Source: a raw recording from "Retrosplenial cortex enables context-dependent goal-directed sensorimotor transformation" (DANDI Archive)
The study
Thirsty head-fixed mice learn to lick for water within 1 s of a 3 ms deflection of one whisker, but only while one of two background noises plays (alternating every 20 trials); licking after a tone is always rewarded. The authors ask how context changes the flow of cortical activity from sensation to movement.

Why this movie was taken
It is one of many task recordings, not chosen for its content. Awake female mouse PB176 is imaged through the skull over the left dorsal cortex by widefield fluorescence; single cells are not resolved. The calcium indicator is jRGECO1a (line inferred): brighter means more neuronal population calcium, but blood volume also alters brightness. One panel shows dF/F minus each pixel's 25th percentile, from -2.7% (black) to +12.8% (white), without haemodynamic or motion correction. Anterior is right, lateral up, midline at the bottom; the top right corner is outside the brain. Pixels are 27.8 µm. Each frame averages 15 raw frames (0.15 s); 200 frames span 0 to 29.85 s. Pink noise plays (whisker not rewarded). Whisker deflections: 2.9 s (first lick about 3.5 s, no water) and 12.6 s (no lick response); no-stimulus trial: 21.9 s (no lick response). Other movements are not listed.

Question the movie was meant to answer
Where and when does cortical fluorescence change around whisker deflections, licking and no-stimulus periods in this context?

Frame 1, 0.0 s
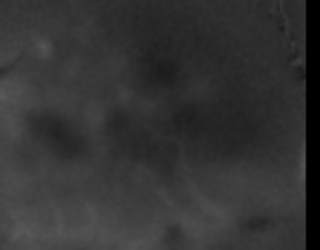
The dorsal cortex of an awake mouse is near its low-activity baseline here, 2.9 s before the first whisker deflection. jRGECO1a follows calcium entering neurons as they spike, so each pixel pools the activity of many cells and their processes, probably weighted toward the upper layers. The view runs from visual and retrosplenial areas posteriorly, through somatosensory cortex, to motor and frontal areas anteriorly.

In other mouse work, a brief whisker deflection reaches barrel cortex through brainstem and thalamus within tens of milliseconds, then secondary somatosensory and whisker motor cortex; licking engages tongue-jaw and premotor areas more widely. With pink noise playing, the same touch earns no water, so the experiment asks how far that touch signal travels toward movement when context makes it worthless.

At this moment most of the cortex sits close to its own 25th percentile, with no strong focus in the sensory or motor areas. Medial and posterior cortex is slightly brighter than the central and frontolateral territory, and several patches dip lower, consistent with uneven spontaneous activity. Faint branching lines near the midline probably follow surface vessels, so blood volume may contribute to these small differences, and one frame cannot separate the two.

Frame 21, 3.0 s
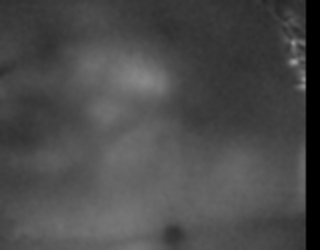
The somatosensory cortex is probably taking in the whisker deflection delivered about 0.1 s ago, but its brightest focus is not clearly a touch response. That lateral focus lies anterior to expected barrel cortex, had already risen by 2.7 s, before the touch, and does not grow now (5.6 to 5.4%). The largest new lateral gain is in the weaker patch just posteromedial to it, at expected barrel cortex: about 3 to 4 percentage points in one 0.15 s step, with a smaller gain toward secondary somatosensory cortex. A broader rise of similar size reaches medial, retrosplenial and frontal motor territory before the first lick at about 3.5 s. The signal may therefore already be spreading toward movement circuits, although touch earns no water here. Tongue-jaw cortex does not join. In other trained mice, touch briefly suppresses orofacial cortex (PMC8285666), but here its signal was already falling from an earlier burst.

The cortex was not quiet beforehand. A lateral focus appeared at 0.2 to 0.5 s, signal fell widely there by 1.1 s, and a tongue-jaw focus reached about 7% at 2.4 s. Ongoing activity thus overlaps the response. Slow blood-volume changes seem unlikely to produce such a quick rise, but new high-contrast speckle at the anterolateral edge suggests movement, which could add motor-related activity or artefact.

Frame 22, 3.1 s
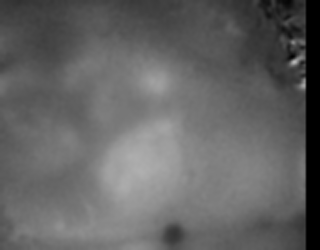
The cortex moves from a local touch response and a diffuse medial rise to a much broader, stronger state within one 0.15 s step, still before the first lick at about 3.5 s. Calcium rises most in a medial patch with fairly sharp borders, from about 3 to 7%, which probably matches limb and trunk somatosensory cortex, perhaps with adjoining motor cortex. This suggests that the mouse has begun a body movement or postural adjustment, with sensory feedback and motor commands driving these neurons together, although no such movement is listed.

Frontal cortex also brightens, and frontolateral territory is no longer clearly dim, so signal is reaching possible premotor and tongue-jaw areas. Preparation to lick, spread of the touch signal and general arousal could each contribute. The lateral focus moves slightly forward into a compact spot, while expected barrel cortex keeps rising but stands out less as its surroundings fill in. The medial rise I placed in motor territory at 3.0 s now looks partly somatosensory. Stronger edge speckle supports movement, so motion may add to the change.

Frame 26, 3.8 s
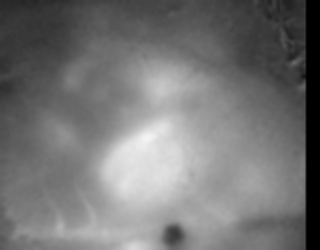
The cortex passes through a strong lateral sensory burst that starts before the first registered lick, then shifts its strongest activity to the probable limb and trunk cortex. The compact lateral focus surges to the display ceiling by 3.3 s, about 0.4 s after the deflection, holds near it to 3.6 s, and has lost about a third of its signal by 3.8 s. That delay is late for the direct touch response, and the spot lies between expected barrel and tongue-jaw sensory cortex. It more likely reflects the snout, mouth or moving whiskers as the animal prepares and makes its lick, since face movement can precede contact with the spout. The compact spot at 3.1 s may have been this signal starting.

Frontal motor territory rises alongside it, as expected for movement drive. The medial patch stays fairly steady until 3.6 s, then brightens sharply, suggesting a further postural or limb adjustment. No water was given, so reward cannot explain it. Medial vessels and retrosplenial cortex flash for a single frame at 3.8 s while edge contrast changes, so brain motion may add to this last rise.

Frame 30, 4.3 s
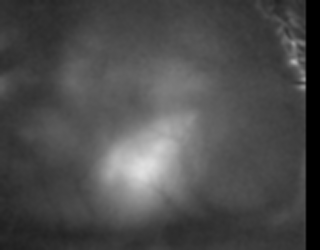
The cortex leaves its broad active state, while the probable limb and trunk cortex stays active longest. Within that patch, calcium surges at 3.9 s in the anterolateral part, where forelimb cortex would lie. By 4.1 s a second strong focus stands posteromedially, toward probable hindlimb or trunk cortex, and it is the brightest part left at 4.3 s. A limb movement followed by a whole-body adjustment could produce this order, but faster decay in the forelimb part would look similar.

Frontal motor territory and the lateral sensory focus fade steadily, as expected if the drive to move and the feedback from mouth or snout are waning after the unrewarded lick. The indicator's own decay slows this fall, and increased blood volume about a second after activity could deepen it.

The bright medial vessels are gone by 3.9 s while the patch still rises, so brain motion probably explains little of the patch's surge I questioned at 3.8 s.

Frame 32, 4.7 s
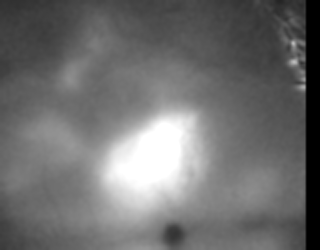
The probable limb and trunk cortex launches a second, stronger burst, so the decline I described at 4.3 s was only a pause. Calcium rises across the whole patch by 4.5 s and drives its core to the top of the display range at 4.7 s. The burst comes 1.8 s after the deflection, too late for a direct touch response. It more likely reflects a vigorous limb or body movement, with sensory feedback and motor commands combined. The probable forelimb and hindlimb parts rise together this time, which weakens the limb-then-body sequence I suggested.

The anterolateral sensory focus does not re-form and frontolateral cortex rises only modestly, giving little sign of renewed licking. A small medial frontal patch and posterior territory, probably including visual cortex, also brighten amid a field-wide rise. In other mouse work, movement and arousal activate such areas together. Edge speckle barely changes, arguing against brain motion as the main cause. The dark midline spot probably marks a fixed feature lacking this signal, rather than inhibited cortex.

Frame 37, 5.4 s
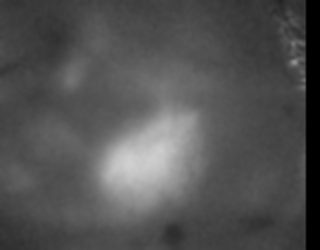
The probable limb and trunk cortex holds its burst until about 5.0 s, then winds down, most likely because the movement driving it is ending. Calcium falls first along the patch's anteromedial margin, where limb motor cortex may lie, while the oblique core stays near the display ceiling. The last peak, at 5.1 s, sits posteromedially, toward probable hindlimb or trunk cortex. Motor drive could be waning before sensory feedback, although unequal peaks would give a similar order. The patch remains well above its surroundings at 5.4 s. In other work jRGECO1a halves in roughly 0.1 to 0.4 s depending on how it is expressed (PMC6181368), so indicator decay may slow the fall but some firing probably continues.

Posterior cortex, probably including visual and retrosplenial areas, brightens to 5.0 s and then fades with the frontal patch, fitting a passing arousal or movement signal. Midline vessels flash at 5.0 s as edge speckle weakens, so brain motion probably inflates the medial part of that peak. Posterolateral cortex now dips, with a dark vessel-like line, suggesting that rising blood volume deepens the decline there.

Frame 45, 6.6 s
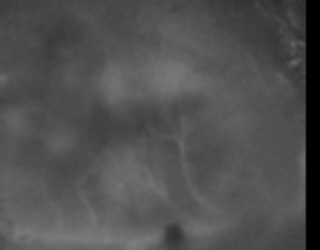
The probable limb and trunk cortex fires two more bouts before it switches off, so the wind-down I described at 5.4 s was premature. At 5.6 s calcium peaks in the patch's anterolateral half, probably forelimb cortex. That half then fades, while a compact posteromedial core, probably hindlimb or trunk cortex, recovers to a second peak at 6.2 s. This fits a shift from forelimb movement to hindlimb or postural adjustment. By 6.6 s the core is barely above its surroundings, so its neurons probably stopped firing almost together.

Posterior cortex brightens with the 6.0 to 6.2 s bout, then fades, suggesting shared movement or arousal drive. As the core collapses, two modest lateral foci appear, possibly whisker or face feedback.

Branching vessels brighten steadily from 6.0 s, joined by a midline strip at 6.5 s. More oxygenated blood draining toward the sagittal sinus could cause this, though a sustained brain shift could too. Blood-volume changes may also deepen the final fall.

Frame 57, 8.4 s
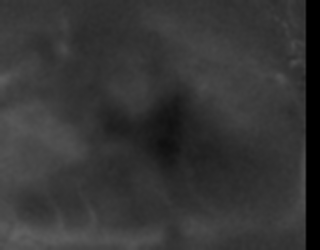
The cortex passes from sustained movement-like activity into a series of brief, separate events, then a quiet state. As the limb and trunk core fades, the lateral activity shifts forward by 6.9 s into a compact anterolateral focus that persists to 7.5 s, possibly reflecting mouth, snout or whisker feedback from an unlisted movement. By 7.8 s that focus has nearly gone, while the probable hindlimb or trunk core, a posterior patch (probably visual cortex) and medial posterior cortex rise together, fitting a short postural or arousal event. The core collapses by 8.1 s as small posterolateral and anterolateral foci appear; these too fade.

At 8.4 s central cortex, near probable forelimb and motor territory, falls well below its baseline. Neurons there may be unusually quiet, but increased blood volume after the bursts could deepen this dip. The branching vessels fade as edge speckle weakens, so blood flow or brain position may be recovering. The midline spot blends in as its surroundings dim, supporting a fixed feature.

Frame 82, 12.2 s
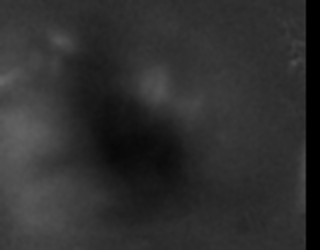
The cortex enters a low-amplitude regime of shifting spontaneous activity with no listed stimulus, and its posterior part switches much faster than the rest. Probable visual cortex swings from 3.4% at 9.9 s to the display floor at 10.05 s and back to 3.6% at 10.2 s, then stays low from about 10.5 to 10.8 s. Retrosplenial cortex tends to swing with it. Spontaneous bouts of oscillation near 5 Hz occur in visual cortex of awake mice, and related ones in retrosplenial cortex (PMC12894671). These swings could be such bouts, but 0.15 s frames cannot resolve that rhythm.

Lateral somatosensory cortex changes more slowly. It sinks to its deepest at about 10.9 s, then by 11.3 to 11.6 s calcium rises there in two adjacent foci, probably spontaneous firing or feedback from small whisker or face movements. Such rapid, local reversals suggest that many dips are pauses in population firing, so blood volume after the bursts explains less than I suggested at 8.4 s, and the "quiet state" there was only momentary. Steady edge speckle argues against large brain motion.

By 12.2 s the lateral foci have mostly faded and probable limb and trunk cortex is very low. The next touch, 0.4 s away, may therefore meet a less active but uneven cortex.

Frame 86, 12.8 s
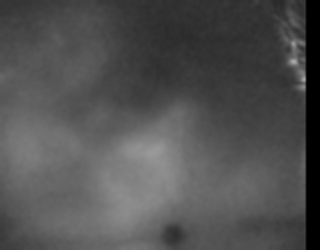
The probable limb and trunk cortex swings from its trough into a broad active state around the unrewarded touch at 12.6 s. Its calcium bottoms out at 12.3 s and has largely recovered by 12.6 s, while posterior cortex, probably visual, brightens beforehand. The touch therefore meets a medial cortex already rebounding, not the very low one I predicted at 12.2 s.

Expected barrel cortex gains about 1.4 to 2 percentage points in the 12.6 s frame and about 1.5 more by 12.8 s. This may include a small touch response, but it barely stands out from the surrounding rise. A small anterior spot at 12.6 s lies near expected tongue-jaw sensory cortex. By 12.8 s the limb and trunk patch rises abruptly, by about 5 points, with a weaker medial frontal increase.

Touch-evoked arousal, a postural reaction or a spontaneous movement could each drive the medial rise, and its earlier rebound leaves the touch's share uncertain. This trial has no lick response, so this pattern need not signal licking, weakening that reading of 3.1 s. Stronger edge speckle suggests brain motion may inflate the rise.

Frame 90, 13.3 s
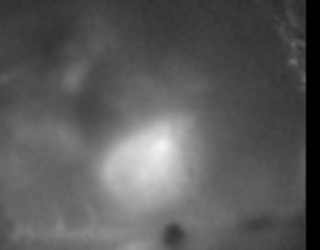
The probable limb and trunk cortex turns the diffuse rise at 12.8 s into a strong, sharply bordered burst, most likely as a limb or postural movement adds motor drive and sensory feedback. Calcium jumps across the patch by 12.9 s, eases to 13.2 s, then surges again by 13.3 s, peaking both times in the anterolateral part, probably forelimb cortex.

A small posterolateral focus appears by 12.9 s and persists. It lies well behind expected barrel cortex, between auditory and visual territory, and the same site lit up during the limb-related bursts from about 3.9 to 6.5 s. Its activity therefore goes with body movement or arousal more than with the touch. Frontolateral cortex stays dim and no compact anterolateral focus forms in this trial without a lick response, which supports linking that earlier focus to licking. A posterior patch, probably visual, stays active through 13.3 s although the cortex around it is already fading by 13.1 s.

Medial vessels flip from dark at 13.1 s to bright at 13.3 s, too fast for blood volume alone; brain motion probably exaggerates the dip and rebound.

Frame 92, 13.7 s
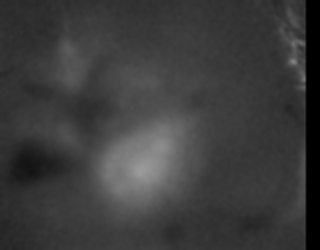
The probable limb and trunk cortex ends its burst quickly, most likely because limb or postural movement, and the feedback from it, is stopping. Calcium falls across the patch at both 0.15 s steps. The anterolateral part, probably forelimb cortex, loses its lead by 13.5 s, leaving a posteromedial core brightest at 13.7 s. The core never rises, so this looks like unequal decay rather than a new hindlimb or trunk bout.

Posterior cortex, probably visual, falls further, into a sharply localised trough by 13.7 s. Its neurons have probably paused together, as I suggested for similar dips before 10.9 s, although local blood volume could deepen it. The posterolateral focus behind barrel cortex fades alongside the limb patch, spreading laterally as it weakens. This supports a link to body movement or arousal rather than a lasting touch response.

Medial vessel contrast vanishes within one step, supporting motion as a contributor to the 13.3 s peak; loss of that artefact may exaggerate the decline.

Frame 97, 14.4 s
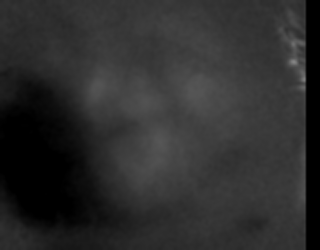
The cortex moves from limb-related activity to a brief band of somatosensory activity, while posterior cortex, probably visual, drops well below its usual level. Probable limb and trunk cortex loses most of its remaining calcium by 14.1 s, fitting the end of movement. A new rise starts lateral to it at 13.8 s and condenses by 14.0 s into a focus in or beside expected barrel cortex. It extends anterolaterally by 14.3 s and breaks into weak foci at 14.4 s. At 1.2 to 1.8 s after the deflection it is too late for direct touch, so whisker, face or forelimb feedback, or spontaneous activity, is likelier. The posterolateral focus that accompanied the limb burst fades.

The posterior trough reaches the display floor by 14.1 s, shrinks in extent at 14.3 s, then spreads medially to probable retrosplenial cortex. The floor lies only a few percent below baseline, so this marks reduced firing, not proven silence. These fast changes, away from the recent burst, favour synchronised pauses in firing over the local blood volume I considered at 13.7 s, though vascular changes could contribute. Steady edge speckle argues against large brain motion.

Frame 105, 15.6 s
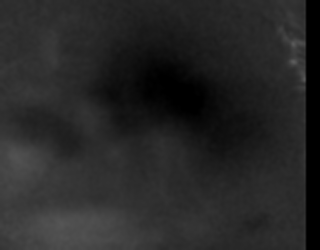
The somatosensory cortex swings from a brief active period into a deep trough, much like the local up and down states of quiet wakefulness known from other mouse work. The weak foci left at 14.4 s are followed by renewed activity: two foci sharpen laterally by 14.6 s, and calcium rises across a broad lateral somatosensory patch by 15.0 s. By 15.2 s only its posterolateral remnants stay active, and by 15.5 s the same territory reaches the display floor, with a weaker dip extending toward frontal motor cortex. At about 2 s after touch, this burst is probably spontaneous, although unlisted whisker or face movement could drive it.

Posterior cortex, probably visual, switches faster: it recovers at 14.6 s, dips at 14.7 s, recovers partly at 14.9 s, falls deeply again by 15.2 s and rises by 15.6 s, alongside probable retrosplenial cortex. These step-by-step reversals strengthen the case for synchronised pauses in firing, while blood volume may deepen the lateral trough. Little change in edge speckle argues against large brain motion.

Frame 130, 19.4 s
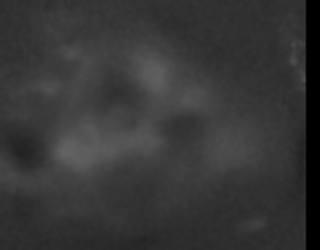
The cortex stays in spontaneous activity, with neighbouring patches taking turns to fire and pause, and no listed stimulus drives it. The lateral somatosensory trough narrows to an oblique band by 16.2 s. At 16.8 s calcium rises in a focus within the former trough while cortex just anterior, toward frontal motor territory, is at the display floor. A broader lateral patch is active at 18.1 s, and much of it is dark again by 18.8 s. These opposing neighbours mean the up and down states I proposed at 15.6 s are more local than one territory-wide swing, and such fast reversals fit population firing better than blood volume.

By 19.4 s activity is more widespread: two anterolateral foci, a band reaching probable limb and trunk cortex, and a weak frontal rise, while part of posterior cortex, probably visual, pauses. Mild arousal or small face movements could recruit these areas together, but the intensity stays far below the earlier limb-related bursts. Edge speckle weakens, so a slow brain shift may contribute slightly.

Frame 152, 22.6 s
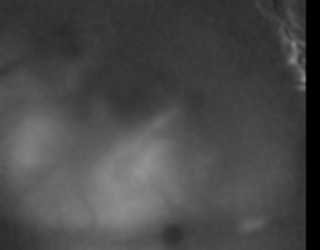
The cortex moves from local spontaneous activity into a broad medial and posterior state without touch, most likely because the mouse begins an unlisted limb or postural movement. At 20.0 s calcium rises in an anterolateral sensory focus and in posterior, probably visual, cortex. Posterior cortex then pauses and recovers several times: it is low at 20.7 and 21.0 s, high at 21.2 s, low at 21.3 to 21.4 s, high at 21.6 s and at the display floor at 21.9 s. This fits synchronised pauses in firing more than slow blood-volume change.

A small anterolateral focus at 21.6 s, before the no-stimulus trial, is followed by a strong one at 22.1 s, close to the site active around the first lick but about half as bright. With no whisker deflection or lick response, spontaneous firing or face movement is likelier, so the tie to licking I supported at 13.3 s weakens.

That focus is gone by 22.2 s. Posterior and retrosplenial cortex brighten from about 22.4 s, and probable limb and trunk cortex follows by 22.6 s. This resembles the order around 12.6 to 12.8 s, so touch need not have caused that rise. Much stronger edge speckle suggests brain motion inflates the change.

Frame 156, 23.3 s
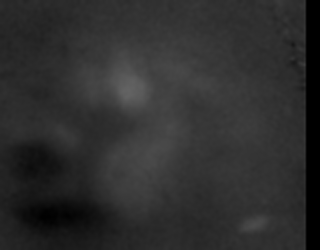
The probable limb and trunk cortex briefly peaks, then switches off, most likely because a short limb or postural movement ends. At 22.8 s calcium is highest in the patch's posteromedial core, toward probable hindlimb or trunk cortex, while the cortex medial and posterior to it already dims. As the patch fades its brightest point drifts anterolaterally, and by 23.1 s the two parts are about equal, which fits unequal decay rather than a new forelimb bout. The patch is still bright at 22.9 s, after the edge speckle has collapsed, so brain motion explains less of this burst than I suggested at 22.6 s, though losing the artefact may steepen the later fall.

Posterior cortex fades first, then drops at 23.3 s into two separate troughs, probably visual and retrosplenial, within one 0.15 s step. Such an abrupt, paired loss fits a shared pause in firing, as at 14.4 s; blood volume following the burst could deepen it.

As the patch wanes, diffuse lateral somatosensory activity condenses into a focus near expected barrel cortex by 23.3 s. With no whisker deflection here, whisker or face feedback or spontaneous firing is likelier. A small medial frontal spot barely changes throughout, so it may be vascular or a surface feature rather than movement-related neurons.

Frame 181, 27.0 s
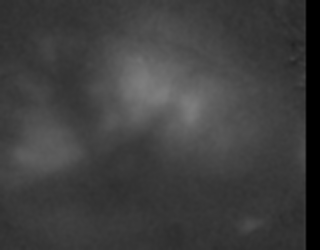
The cortex returns to spontaneous up and down states, now largest and fastest in posterior, probably visual, cortex. That cortex recovers after 23.3 s, drops to the display floor at 23.9 s, rebounds at 24.0 s, dips at 24.2 s and is bright again at 24.3 s. It reaches the floor once more at 24.9 s, flanked by bright frames, and lower levels return around 25.5 s. By 25.8 s calcium is high in a broad band from the lateral side to probable retrosplenial cortex, but the visual part is at the floor by 26.1 s. Whole-territory reversals within one or two 0.15 s steps favour shared pauses and bursts of firing over blood volume.

Lateral somatosensory cortex falls by 24.4 s, forms a strong focus at 25.2 s, weakens, then brightens at 26.4 s while posterior cortex is low. By 27.0 s both are active, so they do not strictly alternate. Two somatosensory foci and a diffuse frontal rise could reflect whisker or face movement, while limb and trunk cortex stays low for most of this time, giving little sign of sustained body movement.

The medial frontal spot turns into an adjacent dark and bright pair around 24.0 s and later returns, as a sharp surface feature would if the brain shifted slightly.

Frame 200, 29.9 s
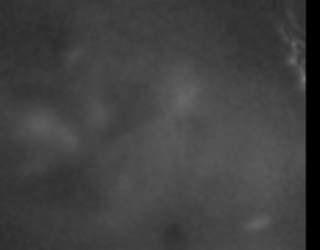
The somatosensory cortex keeps cycling through spontaneous up and down states, and for a moment much of the dorsal cortex joins in. By 27.4 s the lateral foci weaken as probable visual and retrosplenial cortex drop into separate troughs. Calcium then returns in a band reaching probable limb and trunk cortex, about 4% there at 28.1 to 28.4 s. By 28.9 s lateral somatosensory, limb and trunk, and posterior cortex are active together while posterior retrosplenial cortex stays low. Most of this collapses at 29.1 s, but the lateral cortex flickers: a focus between expected barrel and tongue-jaw cortex reaches about 5% at 29.3 s, nearly vanishes at 29.4 s, and another farther forward reaches nearly 6% at 29.6 s. Alternating firing and pauses best fit such fast changes, though blood volume may deepen the dips.

By 29.9 s medial and frontal cortex recovers diffusely. Mild arousal or small movements could drive this, but stronger edge speckle suggests brain motion contributes. With no listed stimulus, lateral activity here cautions against attributing every such rise to touch.

The medial frontal spot remains visible while much of the cortex dims, in keeping with a vascular or surface origin.

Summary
The mouse's dorsal cortex moves between spontaneous local activity and larger bursts that probably accompany movement. jRGECO1a pools calcium from many neurons, and in other mouse work touch signals spread from barrel cortex to motor areas. Just after the first touch, expected barrel cortex gains about 3 percentage points at 3.0 s, beside a brighter lateral focus that had formed before the touch. A compact focus between barrel and tongue-jaw cortex then reaches the display ceiling by 3.3 s, before the first registered lick, and fades after 3.6 s; it probably carries mouth, snout or whisker signals. Probable limb and trunk cortex rises from 3.1 s and fires repeatedly until 6.2 s, reaching the ceiling by 3.9 s and again from 4.7 s, most likely with limb or body movement.

Around the second touch, this medial cortex is already rebounding by 12.6 s; it bursts at 12.9 to 13.3 s and fades by 14.1 s. A weaker posterior, then medial rise follows the no-stimulus trial at 22.4 to 22.8 s. Between these events, lateral somatosensory and probable visual cortex fire and pause independently. Visual and retrosplenial cortex tend to switch together, often within one 0.15 s step. Diffuse medial and frontal activity returns at 29.9 s.

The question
Partly answered. The 3.0 s frame shows new activity at expected barrel cortex, and a broad medial and frontal rise, soon after touch and before the lick; ongoing activity overlaps both. Frames from 3.3 to 3.6 s show the anterolateral focus around licking. The second touch, without a lick response, brings a gain of only about 1.4 to 2 points at barrel cortex in the 12.6 s frame, which barely stands out, while medial cortex rises strongly. At 22.1 s a focus close to the lick-related site recurs at about half the brightness, and at 22.6 s medial cortex rises, without touch or a lick response, so neither pattern is specific. With one trial of each kind, only pink noise, unmonitored movements, uncorrected blood and motion signals, and 0.15 s averaging, the movie cannot establish causes, fast signal order or a context effect.

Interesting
First, probable limb and trunk cortex bursts repeatedly after the first touch and lick, far exceeding the touch response, and a small posterolateral site behind barrel cortex lights up with it in both large bursts. This could be a frustrated or exploratory body movement after no reward, or unrelated movement. I am fairly confident of the activity, but unsure of its cause. Limb and body video across rewarded and unrewarded trials, with haemodynamic correction, would test it.

Second, probable visual and retrosplenial cortex flip together, by up to about 6 percentage points in visual cortex within 0.15 s, for example at 9.9 to 10.2 s and 24.8 to 25.1 s. Steps in visual cortex of a calcium-insensitive control mouse stayed near 1 point. Bouts near 5 Hz occur spontaneously in visual cortex of awake mice, with similar activity in retrosplenial cortex (PMC12894671); these flips could be such bouts, sampled too slowly to show their rhythm. I am confident of the flips and unsure of the rhythm. The unaveraged frames, retinotopic mapping, local electrodes and pupil tracking would test it.

Third, a small medial frontal spot is darker than its surroundings at 0.0 and 15.6 s, but brighter from about 18 s, and becomes a dark and bright pair around 24.0 s. This suggests a vessel or surface feature moved by slight brain shifts; my confidence is moderate. Imaging blood-sensitive reflectance and calcium-insensitive fluorescence there would test this.

